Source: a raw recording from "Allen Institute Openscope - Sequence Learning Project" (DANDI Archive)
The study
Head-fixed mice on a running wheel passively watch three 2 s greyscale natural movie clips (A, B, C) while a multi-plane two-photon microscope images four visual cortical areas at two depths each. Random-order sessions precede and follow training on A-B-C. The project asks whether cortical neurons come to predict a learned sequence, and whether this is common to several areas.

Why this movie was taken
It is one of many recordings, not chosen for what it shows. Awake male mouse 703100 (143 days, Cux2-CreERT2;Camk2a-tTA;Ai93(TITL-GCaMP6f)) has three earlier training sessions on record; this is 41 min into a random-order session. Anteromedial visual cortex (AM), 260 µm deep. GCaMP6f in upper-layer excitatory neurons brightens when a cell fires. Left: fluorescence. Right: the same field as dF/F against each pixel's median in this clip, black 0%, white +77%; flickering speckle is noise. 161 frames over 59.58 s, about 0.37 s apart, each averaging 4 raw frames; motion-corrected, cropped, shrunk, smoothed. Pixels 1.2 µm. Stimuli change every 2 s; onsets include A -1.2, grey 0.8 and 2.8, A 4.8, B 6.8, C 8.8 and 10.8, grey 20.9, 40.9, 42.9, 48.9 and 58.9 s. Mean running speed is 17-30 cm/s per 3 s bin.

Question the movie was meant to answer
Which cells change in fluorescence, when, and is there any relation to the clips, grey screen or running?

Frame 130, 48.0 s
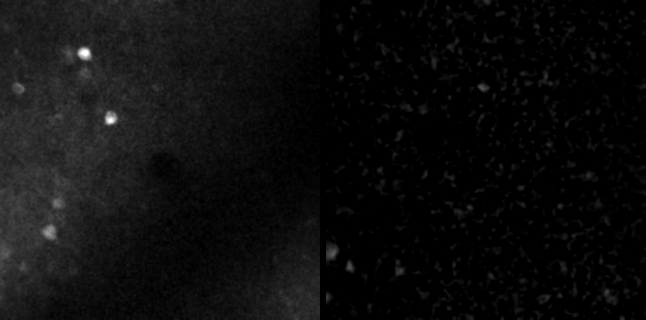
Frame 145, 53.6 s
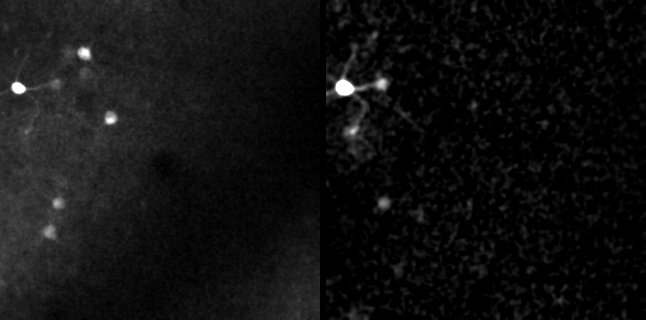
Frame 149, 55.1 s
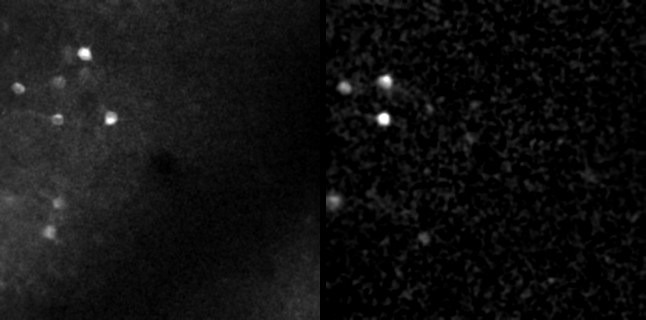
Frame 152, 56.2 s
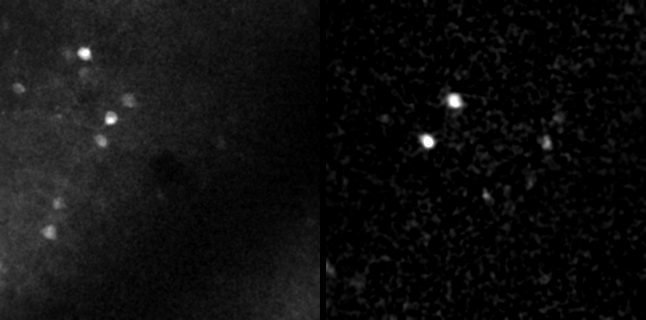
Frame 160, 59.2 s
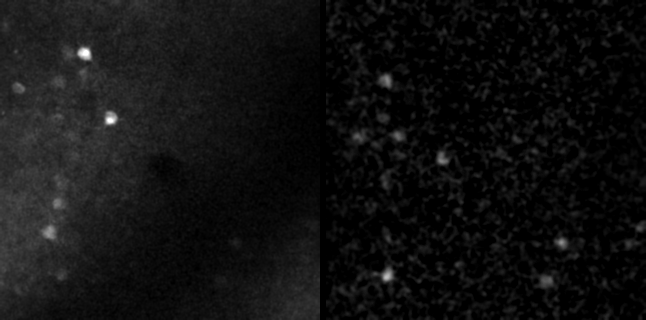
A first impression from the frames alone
Two long-silent neurons fire dendrite-filling bursts within about a second of each other. Seen: the first soma more than doubles at 52.5 s, with several long processes lit. The second jumps at 53.2 s and by 53.6 s is about three times rest, also with processes lit. The notes describe both as flat beforehand, and nothing else in the minute matches them in size or extent. Processes clear within about a frame while somata decay over a second or more, as surface-to-volume predicts. Inference: two such rare events so close together suggest a shared trigger, such as clip C, recurrent drive or a brief state change favouring dendritic calcium spikes. Both cells are unusually visible at rest while most active cells are not, so higher indicator expression could make dendrites detectable; that alone would not explain the large relative somatic rise. Abnormal excitability, known in some GCaMP6 transgenic crosses, should also be considered, although no field-wide discharge accompanies the bursts.

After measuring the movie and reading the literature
Two neurons' big bursts light their dendrites
Two nerve cells in a mouse's visual cortex, quiet for the rest of the minute, became very bright 0.7 seconds apart and briefly lit up their branches; similar events occur in this mouse's other two recordings, and nothing firm shows that the two shared a trigger.

Two tests that would settle the shared-trigger claim could not be run: a full-session shuffle with pupil data, and raw-rate timing of soma against dendrite.

What is seen: two of two named neurons in anteromedial visual cortex, flat until 52 s, brighten with onsets 0.74 s apart, to at least 1.39 and 1.92 dF/F; the display clips both. Processes light in the same frames and fade within one or two, while somata take about 1.5 s.

Could processing produce this? Averaging four raw frames hides onset order and may shorten or merge events; clipping lowers peaks; smoothing and the dF/F panel could exaggerate faint lines, but the processes are also visible in the fluorescence panel. Registration is steady to 0.1 px and reference cells to 3%. The one-minute excerpt cannot show that cells are silent for long, and choosing the pair after viewing inflates its apparent rarity.

What is inferred: strong spike bursts back-propagating into in-plane dendrites. Global, soma-coupled dendritic transients are known in upper-layer neurons of awake mice (PMC6821494) and in layer 5 of visual cortex (PMC6974354). Local dendritic spikes are not excluded.

Several measurements went against my first reading. Both neurons rank 3 and 4 of 73 in resting contrast, yet in the same mouse's other two movies only one of seven dendrite-filling cells ranks in the top ten, so strong labelling is not the general reason dendrites show. Five of nine such cells rank in their movie's top three for absolute somatic rise, but four rank 15-29. Two other cells in this movie have equal or comparable relative rises without long processes. The pairing has a 2.5% chance for two random events, and two close pairs in three movies against 0.34 expected gives p = 0.04, post hoc. Active objects were slightly more numerous than usual in frames 143-147.

Against a rare, jointly triggered event: ten such onsets occur across three movies of this mouse. Four days earlier, a cell at the second neuron's mapped position fires two, in grey and in clip A. Neither cell responded to five of five earlier C presentations. No field-wide discharge resembles the epileptiform events found in one of seven mice of this genotype (PMC5604087). None of three movies of other mice shows a clear event, but mouse, running and display range are confounded there.

The events are real and of a known kind. Clustering is unestablished, and the claim extends to one mouse only. No source paper was found.

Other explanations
1. Shared brief trigger (recurrent drive, arousal). For: pooled p = 0.04, second close pair in the LM movie, slightly raised activity in frames 143-147. Against: post hoc; the probable match of cell 2 fires without cell 1 on day 139. About 20%; untested in the full session.
2. Clip C drives both. Against: 5 of 5 earlier C presentations silent, different phases. About 5%.
3. Locally generated dendritic calcium spikes. Order is not resolvable at 0.37 s. Neither supported nor excluded; about 25%, compatible with either timing account.
4. Epileptiform activity. PMC5604087 reports it in 1 of 7 mice of this genotype, as population-wide events. No field-wide discharge here. About 3%; a small field can miss it.
5. Motion or focus. Shift at most 0.1 px, references within 3%. About 1%.
6. Some lit sites belong to neighbours. Likely in part for the blob near (57,82).

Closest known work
Nearest: PMC6821494 (opened, passages): L2/3 pyramidal cells in motor cortex of behaving mice, soma and dendrite imaged together; most dendritic calcium transients coincide with global events, and back-propagated transients decay differently in soma and dendrite. Same: soma and branches light together. Differs: area, microscope, one cell at a time, so no pairing. What is left as new is only the 0.7 s pairing of two cells, which is not established.
PMC6974354 (opened, passages): L5 neurons in awake mouse V1, strong soma-trunk-tuft coupling independent of visual stimulation and locomotion. Differs: layer, apical compartments, GCaMP6s.
PMC5604087 (opened, passages): epileptiform population events in GCaMP6 crosses. Differs: population-wide.
PMC8060029 (opened, passages): spikes against fluorescence in the same line; bursts over 5 spikes excluded.
PMC8979587 (abstract only): branch-specific failure of back-propagated calcium in L2/3 cells.
PMC10849505 (opened, passages): V1 sequence learning; no dendritic events in the passages read.

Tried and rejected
Motion, focus, duplicate frames: rejected. Clip-C locking: rejected. "Nothing matches in size": false for soma dF/F. Rarity: rejected. Resting contrast as the general reason for visible dendrites: failed in 6 of 7 cells of the other movies. Automated skeleton detector: finds both events, but adds edge blobs and misses the visible frame-48 event of rec_16015676; its main-movie pairing p = 0.041 counts an edge pair and is not relied on.

